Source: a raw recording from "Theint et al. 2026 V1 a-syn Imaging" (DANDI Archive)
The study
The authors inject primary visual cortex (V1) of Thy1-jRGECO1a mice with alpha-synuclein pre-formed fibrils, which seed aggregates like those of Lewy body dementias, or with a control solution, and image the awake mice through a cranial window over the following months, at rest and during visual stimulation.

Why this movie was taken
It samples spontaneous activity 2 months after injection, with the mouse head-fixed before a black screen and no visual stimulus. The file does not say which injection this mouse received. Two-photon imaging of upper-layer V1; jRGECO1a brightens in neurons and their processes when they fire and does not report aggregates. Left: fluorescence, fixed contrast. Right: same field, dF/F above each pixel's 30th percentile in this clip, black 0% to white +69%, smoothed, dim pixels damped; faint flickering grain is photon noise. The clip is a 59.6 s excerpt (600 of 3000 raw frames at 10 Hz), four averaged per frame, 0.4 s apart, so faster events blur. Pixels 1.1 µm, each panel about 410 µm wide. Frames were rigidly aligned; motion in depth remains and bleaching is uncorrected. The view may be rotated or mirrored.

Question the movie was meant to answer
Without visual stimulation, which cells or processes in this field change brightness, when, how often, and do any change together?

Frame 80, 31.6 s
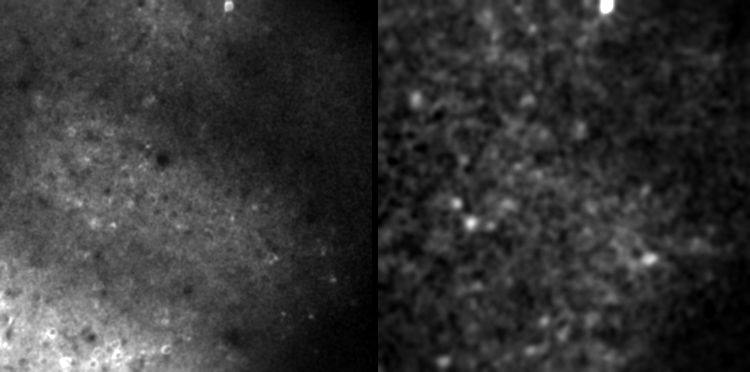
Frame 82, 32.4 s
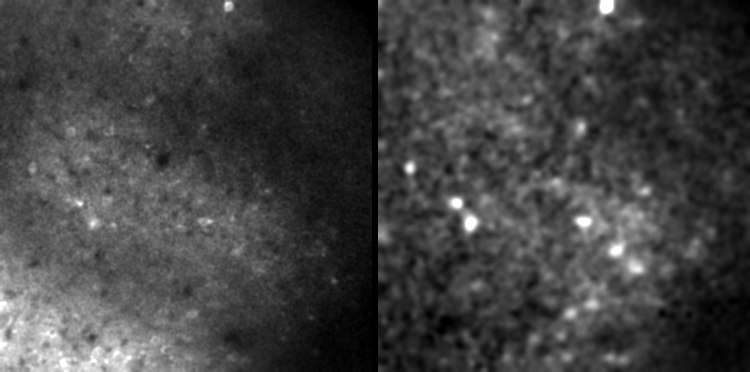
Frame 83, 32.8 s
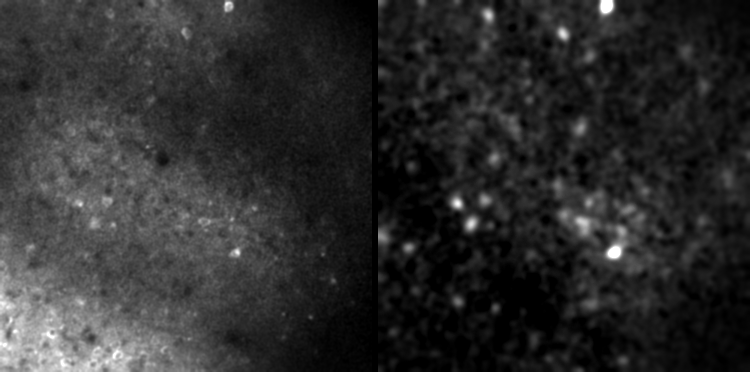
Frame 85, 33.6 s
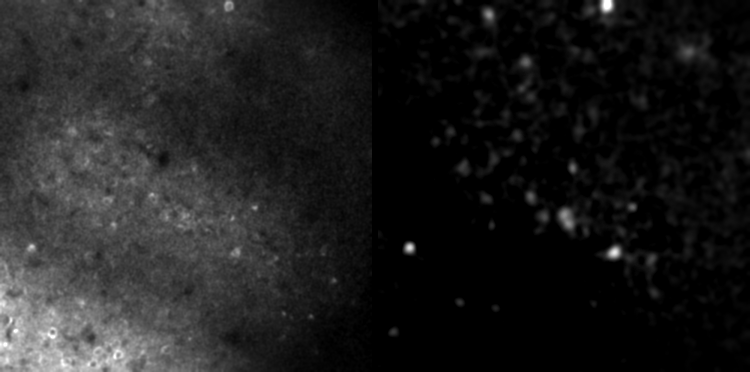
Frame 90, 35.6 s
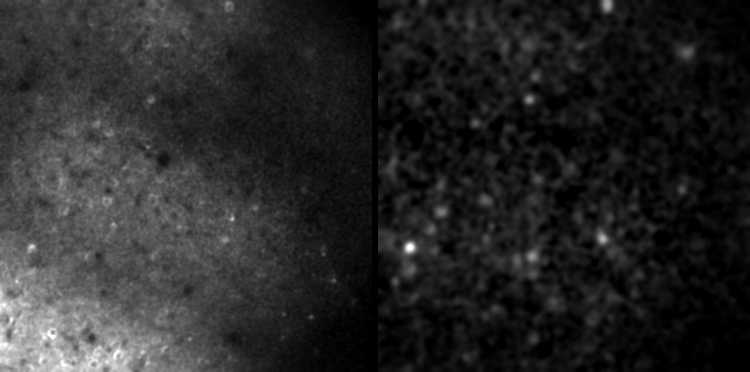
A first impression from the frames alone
Deep neuropil silences recur about every 4 to 5 s after 30 s. Seen: the notes place near-complete neuropil troughs at about 30.0, 34.4, 39.2, 43.2, 48.0 to 48.8, 53.2 and 57.6 to 58.0 s, a spacing of roughly 4 to 5 s. Between them, rises come at irregular times. The notes judged the rises arrhythmic and did not consider the silences. Inference: a slow permissive cycle, such as arousal or a cortical state fluctuation, may gate when input can arrive, with irregular pulses inside each cycle. The troughs were picked after the fact and the first half is less regular, so chance is a real alternative, as are slow haemodynamic absorption or slow depth motion.

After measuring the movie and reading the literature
Field-wide dimming is real; its rhythm is unproven
In one minute from a resting mouse's visual cortex, the glow of the whole field dips by 3 to 10% at all seven reported moments, but whether those dips keep a 4 to 5 second beat cannot be told from so short a clip and is not seen in five other movies.

The tests that would decide this could not be run: the clip is 600 of 3000 frames, and neither pupil nor running was available. What follows concerns one minute in one mouse, with five other one-minute movies for comparison.

The dips are real. All seven reported times are local minima of the field mean, 3-10% below its median, with at least 34 of 36 tiles dimmed. They are far above pixel noise and do not follow in-plane shift. Such field-wide fluctuation occurs in all five other movies.

They are not silences. The right panel shows black below each pixel's 30th percentile, and bright spots remain at seven of seven dips by one count and six of seven by another. They do not begin at 30 s: the deepest is at 20.4 s, and there are 11 minima at or below 0.97 in the first half and 10 in the second.

The beat is unsettled. The seven are evenly spaced (CV 0.083) but come from 21 minima, and three others as deep as the shallowest were left out. Chains this long arise in 21% of AR(1) surrogates, though that test barely detects planted rhythms. Searching all frequencies gives no significant peak (P=0.32 and 0.47), again with low power. Against my reading, the chosen band is in excess: P=0.007 overall, 0.015 in the second half, 0.025 allowing for choice of half and 0.021 without the 32 s burst. But the band was suggested by these dips, the first half has none (P=0.93), and no other movie of five has whole-clip excess. The same mouse at 4 months has suggestive intervals (second half P=0.032 and 0.004).

Four-frame averaging could fold breathing to 0.2 Hz but passes only 7-9% of it. The excerpt matters more: 60 s holds too few cycles. Choosing baselines per clip makes dips look like silence.

The cause is untested. Bright spots rise with the field mean in six of six movies, but negative spots also do so in some (main r=0.43), so part of that link is not firing. Gain is disfavoured by steady spots (slopes 0.17-0.23, 95% intervals below 1). The dark-hole ratio argues weakly against depth motion, while sharpness correlations leave it open; absorption is untested. Arousal gating is inference.

Shared V1 neuropil fluctuation is known (PMC5519560). Only the spacing would be new, and it is not established. The source paper could not be read.

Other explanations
1) Real but brief 4-5 s arousal or state cycle: about 15%. For: band P 0.007-0.025; interval hints in the same mouse at 4 months. Against: first half P=0.93; 0 of 5 other movies with whole-clip band excess; band chosen after seeing the dips. 'Gates input' is untested: no pupil, running or input measure.
2) Motion in depth or haemodynamic absorption as main cause: about 10%; not excluded. Against depth: dark-hole/surround ratio hardly follows the field mean (12 holes, SD 0.009, r=0.11; 0.982-1.007 at the dips). For: relative sharpness anticorrelates with the mean (r=-0.66), template correlation too (r=-0.49), template amplitude follows it (r=0.78); normalisation and cell firing can give these. Absorption has no test here.
3) Laser or detector gain: about 4%. 52 unsaturated spots have median slope 0.10 against the field (gain predicts 1; IQR -0.63 to 1.03). Steady spots chosen in one half and tested in the other: 0.23 (95% interval -0.28 to 0.85) and 0.17 (-0.54 to 0.88), n=13. Against this: the constant hole/surround ratio is also what gain would give, and individual spots are noisy.
4) In-plane motion or registration: about 1%.
5) Undershoot after the 32.4 s burst: may explain the 34.4 s dip only.

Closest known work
Nearest: PMC5519560 (passages opened). Same: mouse V1 neuropil modulations shared across at least 200 µm and dependent on brain state. Differs: noise correlations during gratings, OGB and GCaMP6s. Left as new: only the 4-5 s spacing of dips, which is not established here.
PMC5105162 (passages opened): V1 noradrenergic axons coherent with pupil at 0.03-0.4 Hz, a broad band that includes 0.2 Hz; axons, not cortical neuropil.
PMC9950142 (passages opened): neuropil calcium follows LFP slow oscillations, anaesthetised somatosensory cortex.
PMC7758730 (passages opened): global 3-6 Hz fluctuations, much faster.
PMC8643497 (passages opened): awake S1 after fibril seeding; synchrony raised during whisking, not at rest; cells, not neuropil timing.
Abstracts only: PMC5648115, PMC6181368.

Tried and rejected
Interval CV and share, autocorrelation, Welch band power; fixed-band and any-frequency spectra, threshold sweep; chain test, nearly blind to planted rhythms. First planted set (6% dips, more jitter): chain 10%, band 24%. Sharpness divided by mean squared is not a clean focus measure. Spots chosen for low variance over the whole clip are biased, so cross-validated. Duplicate frames: 0. Processing: four-frame averaging could fold 2.3 or 2.7 Hz breathing to 0.2 Hz but passes only 7-9% of it, so a 4% ripple would need about 50% modulation; it cannot readily make the dips. Averaging does hide dips shorter than 0.4 s.

